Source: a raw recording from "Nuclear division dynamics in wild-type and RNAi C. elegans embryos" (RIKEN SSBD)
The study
A collection of 3D time-lapse recordings of early C. elegans embryos, either wild type (N2) or with one gene silenced by RNAi, made to measure nuclear division dynamics. The record lists at least two cyk-1 RNAi embryos and several wild-type ones.

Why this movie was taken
It is one recording of that collection, not chosen for what it shows, and it may be uneventful. It shows one embryo after RNAi of cyk-1 (F11H8.4; the gene encodes a formin, an actin-assembly protein). Imaging is label-free DIC (grey): there is no fluorescent marker, and contrast comes from differences in refractive index. The six panels are six focal planes of the same embryo at the same time, 3.5 µm apart, in reading order (three above, three below), so a nucleus can pass from one panel to the next; the panels are not six embryos. 0.158 µm per pixel. 180 frames, 40 s apart, 0 to 119.3 min; time zero is the start of recording, and time since fertilisation is not recorded. Anterior is not marked. Frames were shrunk and each divided by its median brightness, so overall brightness changes over time are not meaningful. 23 frames are missing and appear black.

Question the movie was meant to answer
When and where do nuclei divide in this cyk-1 RNAi embryo, and how do its nuclei and cells change over the recording?

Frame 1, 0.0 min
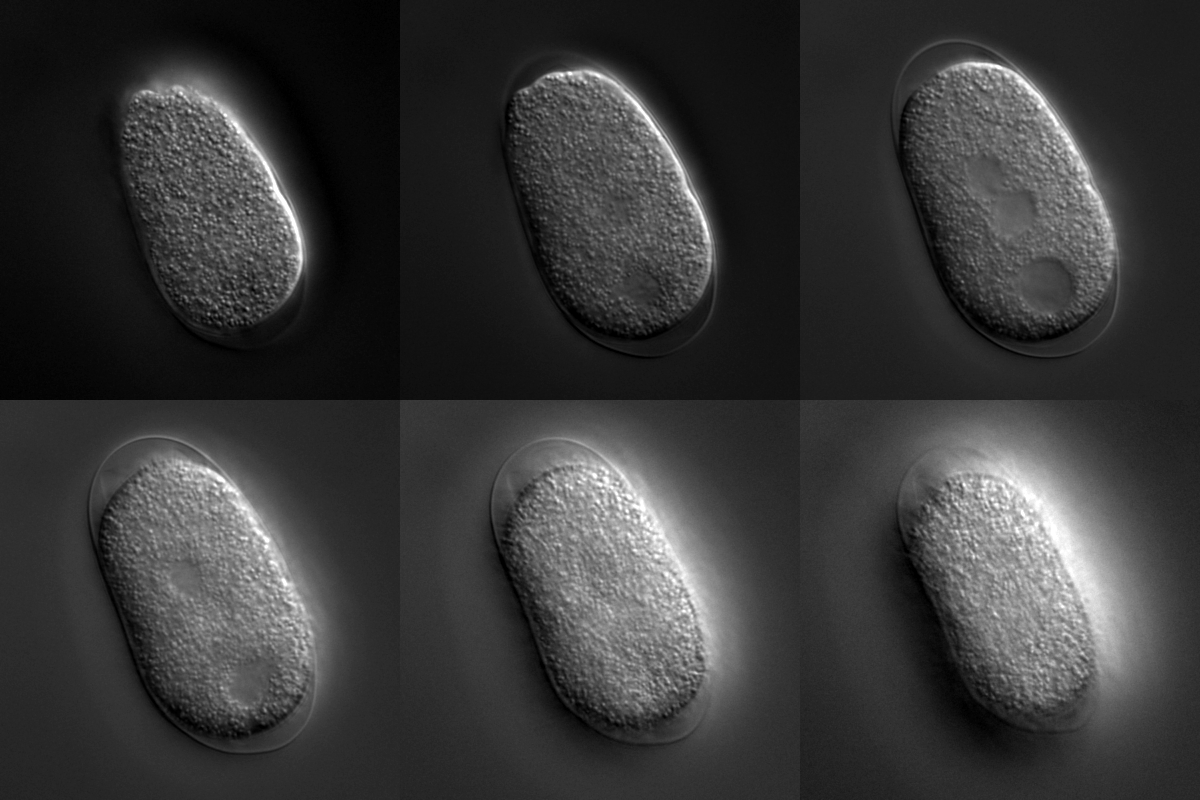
The system is a *C. elegans* embryo in its eggshell, probably still a zygote. Its yolk-granule-packed cytoplasm scatters light, whereas nuclei exclude granules and appear as smooth discs. Normally the oocyte finishes meiosis and expels two polar bodies, then the maternal pronucleus travels along sperm-centrosome microtubules to meet the paternal one near the posterior. The pair centres, a mitotic spindle forms, and an actomyosin ring splits the cell unequally into AB and P1. CYK-1 assembles the unbranched actin filaments of that ring, so its depletion tests whether nuclei keep dividing when cytokinesis is compromised; in other work, they do, producing multinucleate cells.

Here the cytoplasm is continuous, with no membrane between nuclei. A large round nucleus lies near one end, and a second sits near mid-embryo with a slightly smaller round disc touching it, seen in two planes. These are most likely three pronuclei before meeting: the end one probably paternal, which would make that end posterior, and the central two maternal, migrating. An extra maternal pronucleus would fit failed polar-body extrusion, which severe actin depletion causes in other work (PMC2323969); no polar body is visible under the eggshell at the other end. An already failed first division is a less likely alternative. The cortex shows only a shallow one-sided indentation, perhaps weak pseudocleavage, and no cleavage furrow.

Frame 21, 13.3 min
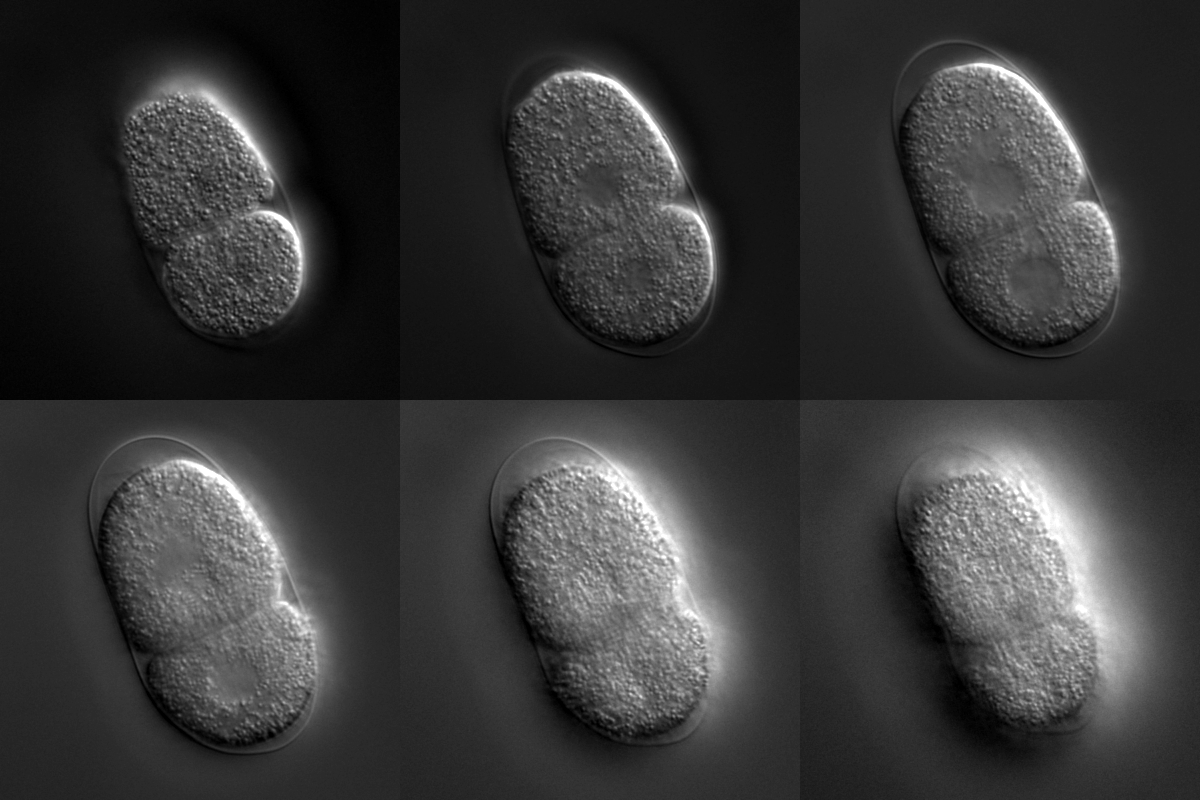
The embryo completes its first mitosis and furrows deeply, so the nuclei at the start were indeed pronuclei in a zygote, and there are three of them. The two touching discs move posteriorly together and reach the paternal pronucleus by about 1.3 min; all three keep round outlines as they pack together and centre by 4.7 min, with one lying above the other two. The embryo has therefore probably kept an extra maternal chromosome set. The early indentation has relaxed, as a pseudocleavage furrow would. The nuclear outlines are lost between 6.0 and 6.7 min, consistent with envelope breakdown and spindle assembly, and by 8.7 min a single elongated granule-free zone indicates anaphase as shallow indentations appear on both sides. All three pronuclei apparently enter one bipolar division.

The furrow then deepens quickly, and by 13.3 min a boundary separates a larger AB-like cell from a smaller P1-like cell, each with one reforming nucleus. This asymmetry supports the inferred posterior end. Spindle positioning and equatorial contractility therefore still work, probably because CYK-1 depletion is partial or residual actin suffices. DIC cannot show whether the last bridge has sealed, so later regression remains possible.

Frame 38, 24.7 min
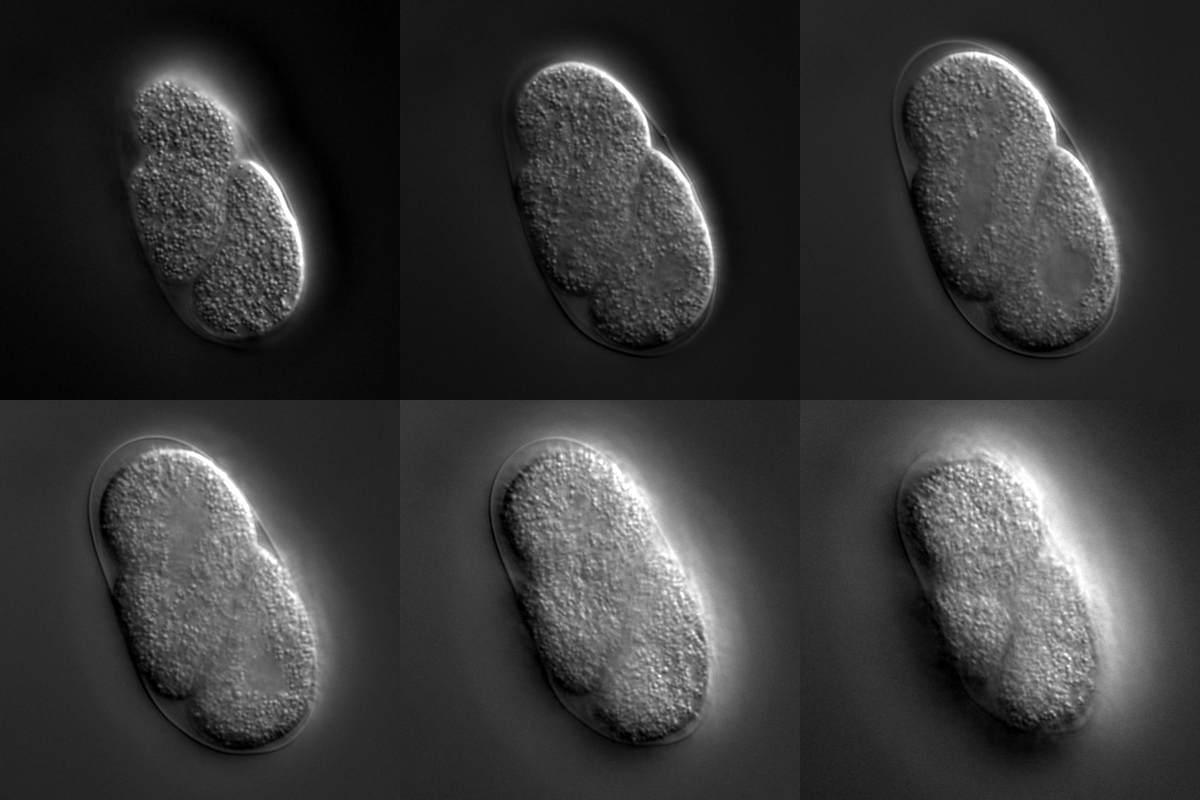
AB enters mitosis ahead of P1, and the first division has held. Both daughter nuclei swell into smooth discs through interphase. By 22.7 min AB's nuclear outline has dissolved into a diffuse clearing, consistent with envelope breakdown, while P1's nucleus is still round. At 24.0 min AB's clearing is a band lying across the embryo, the transverse spindle orientation usual for AB. By 24.7 min it is a long granule-free zone turned close to the embryo's long axis, probably an anaphase spindle, and AB's surface is pinched into two lobes. P1's clearing remains undivided, though its edge is softer. In wild type, AB's lead of about two minutes reflects its larger size and richer share of mitotic activators, so this PAR-dependent asymmetry seems preserved.

The elongating AB slides alongside P1 within a single 40-second interval, turning their transverse boundary oblique. Probably spindle elongation in a confining eggshell forces this skew, as in normal embryos, where it helps set the dorsal–ventral axis. The persistent AB–P1 boundary weakens the earlier concern about regression. AB's new furrow is still partial, so its cytokinesis is untested.

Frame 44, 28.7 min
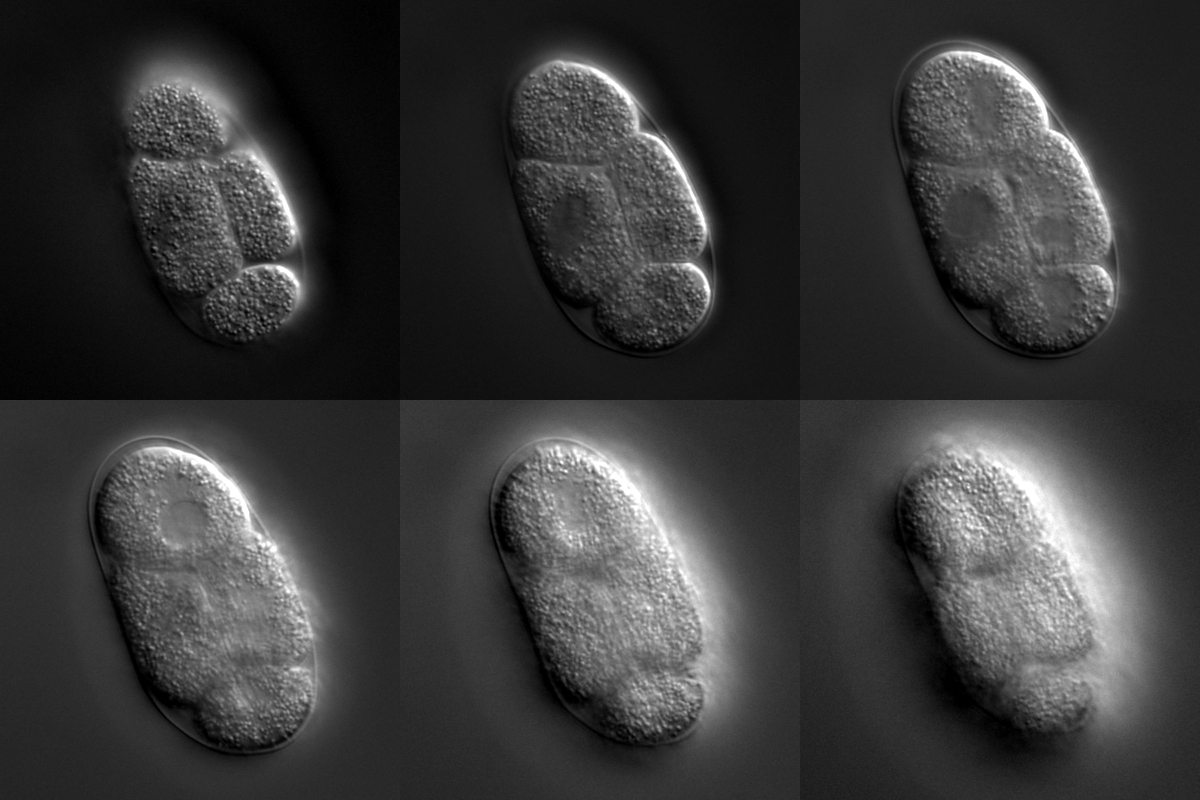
The embryo completes its second round of divisions and reaches the normal rhomboid four-cell arrangement, so its contractile machinery has now cut AB and P1 as well as the zygote. By 26.0 min a membrane crosses AB between ABa and the displaced ABp, while P1's round nuclear clearing has become a long streak along the cell, consistent with mitosis on the embryo's long axis. P1 starts to indent at 26.7 min, about two minutes behind AB, and by 28.0 min a boundary separates a larger EMS-like cell from a smaller posterior P2-like cell, as expected of PAR-polarised division.

All four cells contain granule-free clearings by 28.7 min; ABp's nucleus is the largest and clearest, probably because the AB daughters began rebuilding their nuclei earlier. P2 abuts both ABp and EMS, the contacts through which Notch and Wnt signals pass in wild type. Three apparently successful cleavages favour incomplete CYK-1 depletion, though the newest boundaries could still regress.

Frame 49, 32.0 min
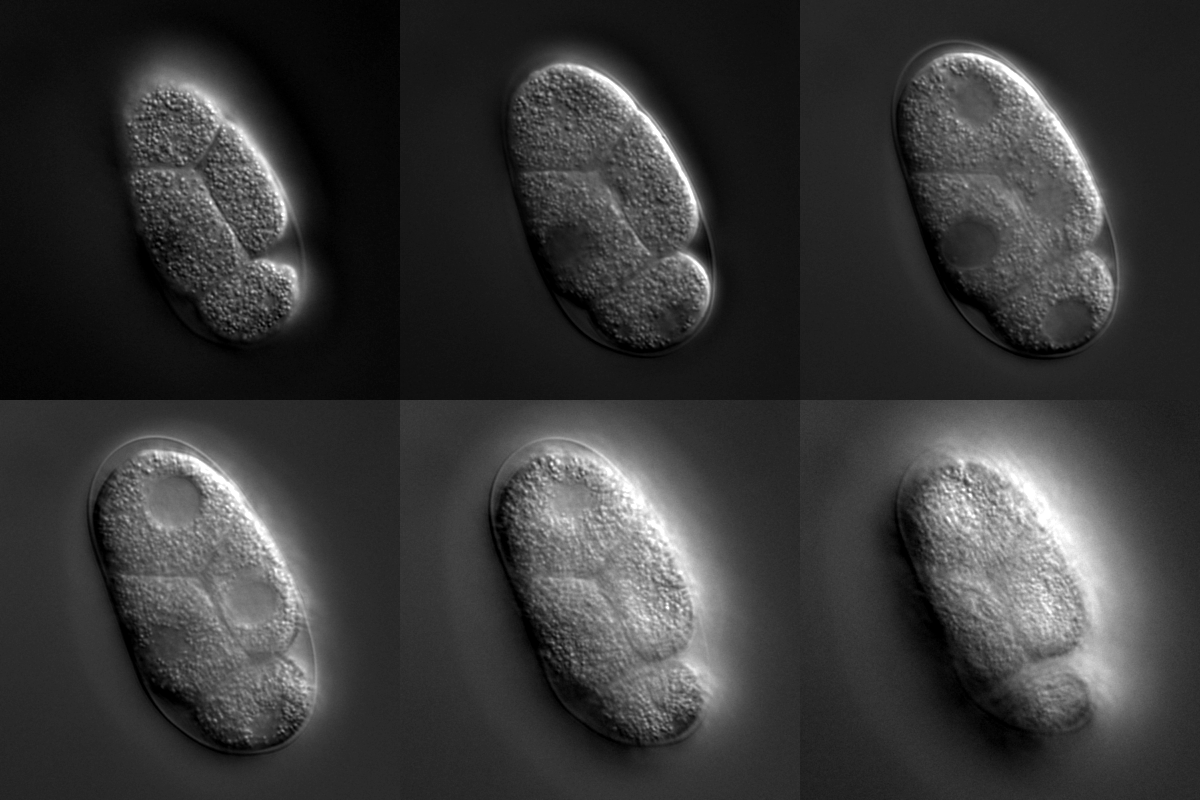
All four cells are now in interphase, rebuilding round nuclei and widening their contacts with one another. ABa, ABp and EMS each hold one smooth, granule-free nucleus. P2's diffuse clearing rounds up near its posterior end by 30.7 min. The EMS nucleus becomes a large, sharply outlined disc by 31.3–32.0 min, deeper in the embryo than its earlier clearing. Nuclear import probably drives this swelling as DNA replicates, though DIC cannot show replication.

EMS also spreads anteriorly against ABa. The deep notch between them fills gradually, and by 32.0 min they share a distinct membrane contact, while the EMS–ABp boundary becomes more oblique. Probably cortical tension falls after mitotic rounding, letting cadherin adhesion enlarge contacts, a balance known from other embryos. The gap between EMS and P2 stays open at the surface.

No boundary regresses and I see only one nucleus per cell, which strengthens the view that all three cleavages held despite the RNAi.

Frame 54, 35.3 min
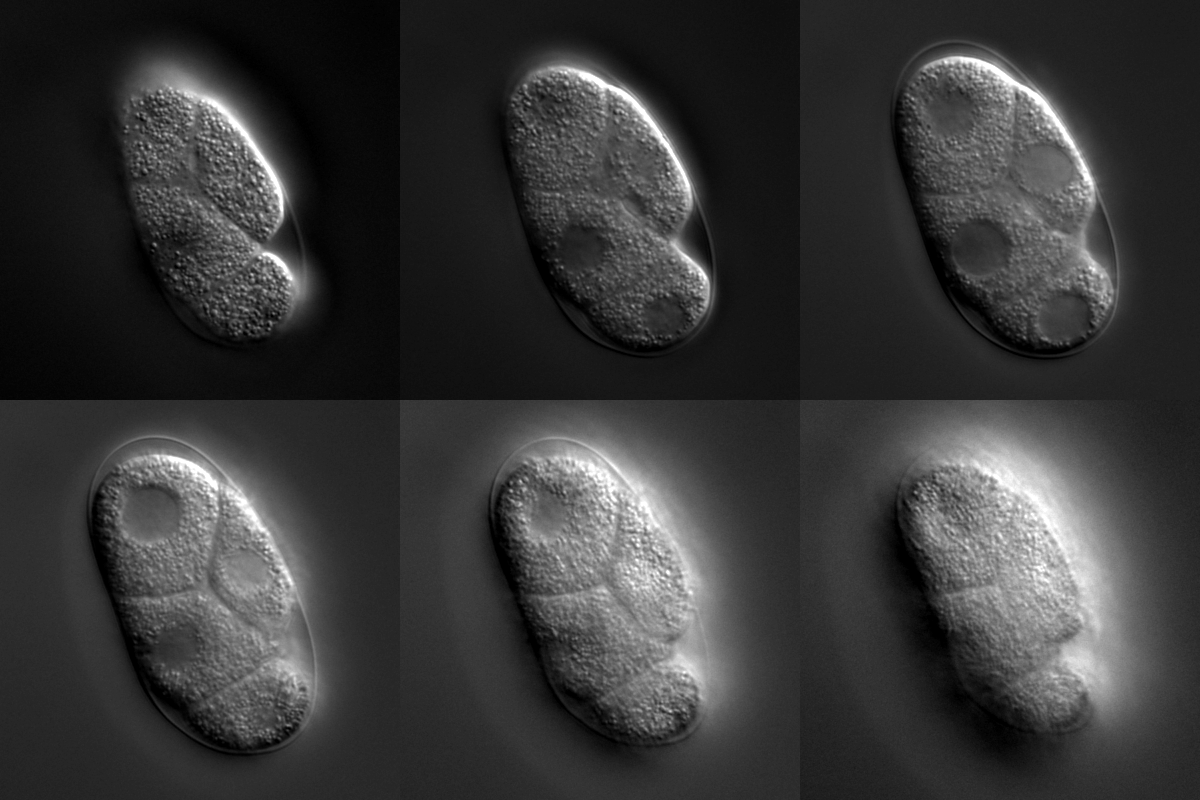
EMS shifts forward along ABa while all four cells stay in interphase, so the embryo is rearranging neighbours rather than dividing. EMS's nucleus moves anteriorly and rises toward shallower planes from about 33.3 min. The ABa–EMS boundary lengthens and, by 35.3 min, runs nearly along the embryo's long axis. ABa's nucleus meanwhile drifts slightly away from that contact. Cortical tension and adhesion within the tight eggshell probably drive this sliding, although some rotation of the whole embryo could contribute.

EMS's rear end narrows, and ABp appears to occupy more of the space between it and P2. The EMS–P2 contact therefore looks smaller in these planes; in wild type this contact carries the Wnt and Src signals that polarise EMS.

The ABp–P2 boundary fades in shallow planes but becomes distinct deeper, which suggests a tilted interface more than regression, though shallow regression cannot be excluded. Each cell still has one intact, round nucleus, with no sign of envelope breakdown.

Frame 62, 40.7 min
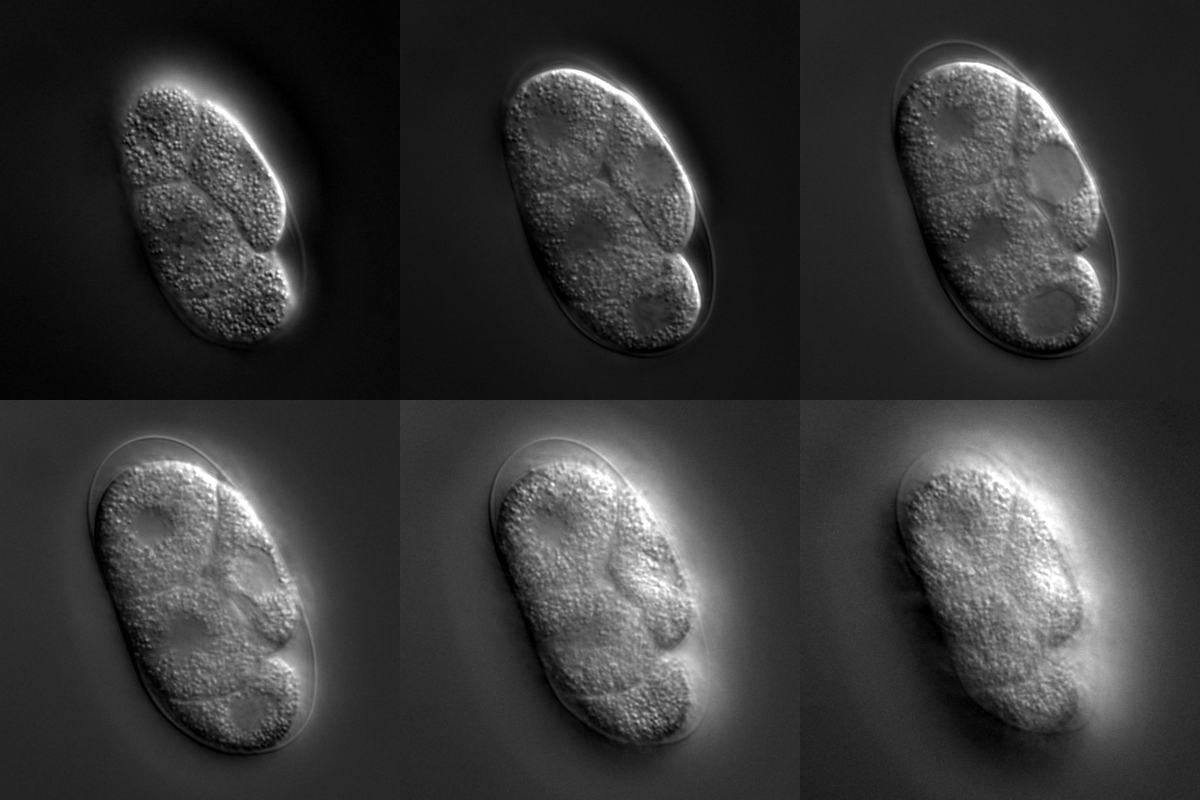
ABa and ABp now enter mitosis together, while EMS and P2 remain rounder and probably earlier in the cycle. Through 39.3 min both AB daughters keep broad nuclear discs, though ABa's edge is already softening. By 40.7 min each has only a smaller, blurred clearing with granules closing in. This fits nuclear envelope breakdown and granules mixing into the former nuclear space. P2's nucleus stays large and round, consistent with the slower cycle of the germline lineage. EMS still has a broad, smooth clearing, so I cannot say whether its envelope is intact; in wild type the AB daughters divide almost together, with EMS usually a couple of minutes later, and this order appears here.

EMS also extends rearward as P2 bulges toward it, narrowing their gap. They appear to touch by 40.7 min, so the shrinking contact noted earlier was not lasting. Changing cortical tension probably contributes. No new furrow has formed, and the older boundaries persist, although some are faint, leaving cytokinesis in this round untested.

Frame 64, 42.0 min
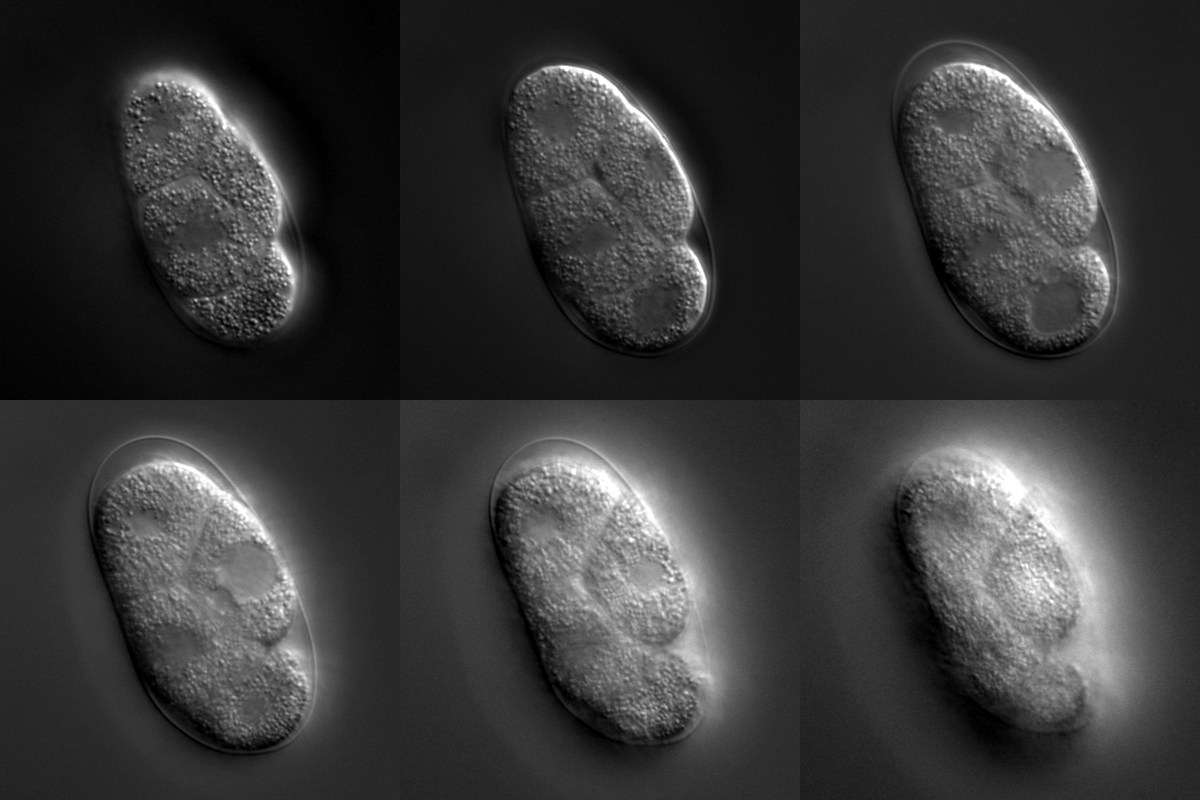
The four cells shift together in depth while mitosis continues, so the embryo appears to roll about its long axis inside the eggshell. Between 41.3 and 42.0 min, the clearings of ABa and ABp become plain in the shallowest plane, while EMS appears as a rounded, well-outlined cell in the deepest. Forces from mitotic rounding and cortical flow probably drive the roll, although independent shape changes could contribute.

EMS's broad clearing becomes scalloped on the side facing ABa, suggesting prophase or envelope breakdown, perhaps with spindle asters distorting the nuclear edge. ABa's narrow clearing spans most planes, so its spindle may lie along the viewing axis, but chromosomes are not resolved and anaphase cannot be called. P2's nucleus is still distinct but more angular, possibly an early sign of mitosis.

The ABa–EMS boundary fades in shallow planes yet persists deeper, which the roll could explain; shallow regression remains possible. No new furrow is visible.

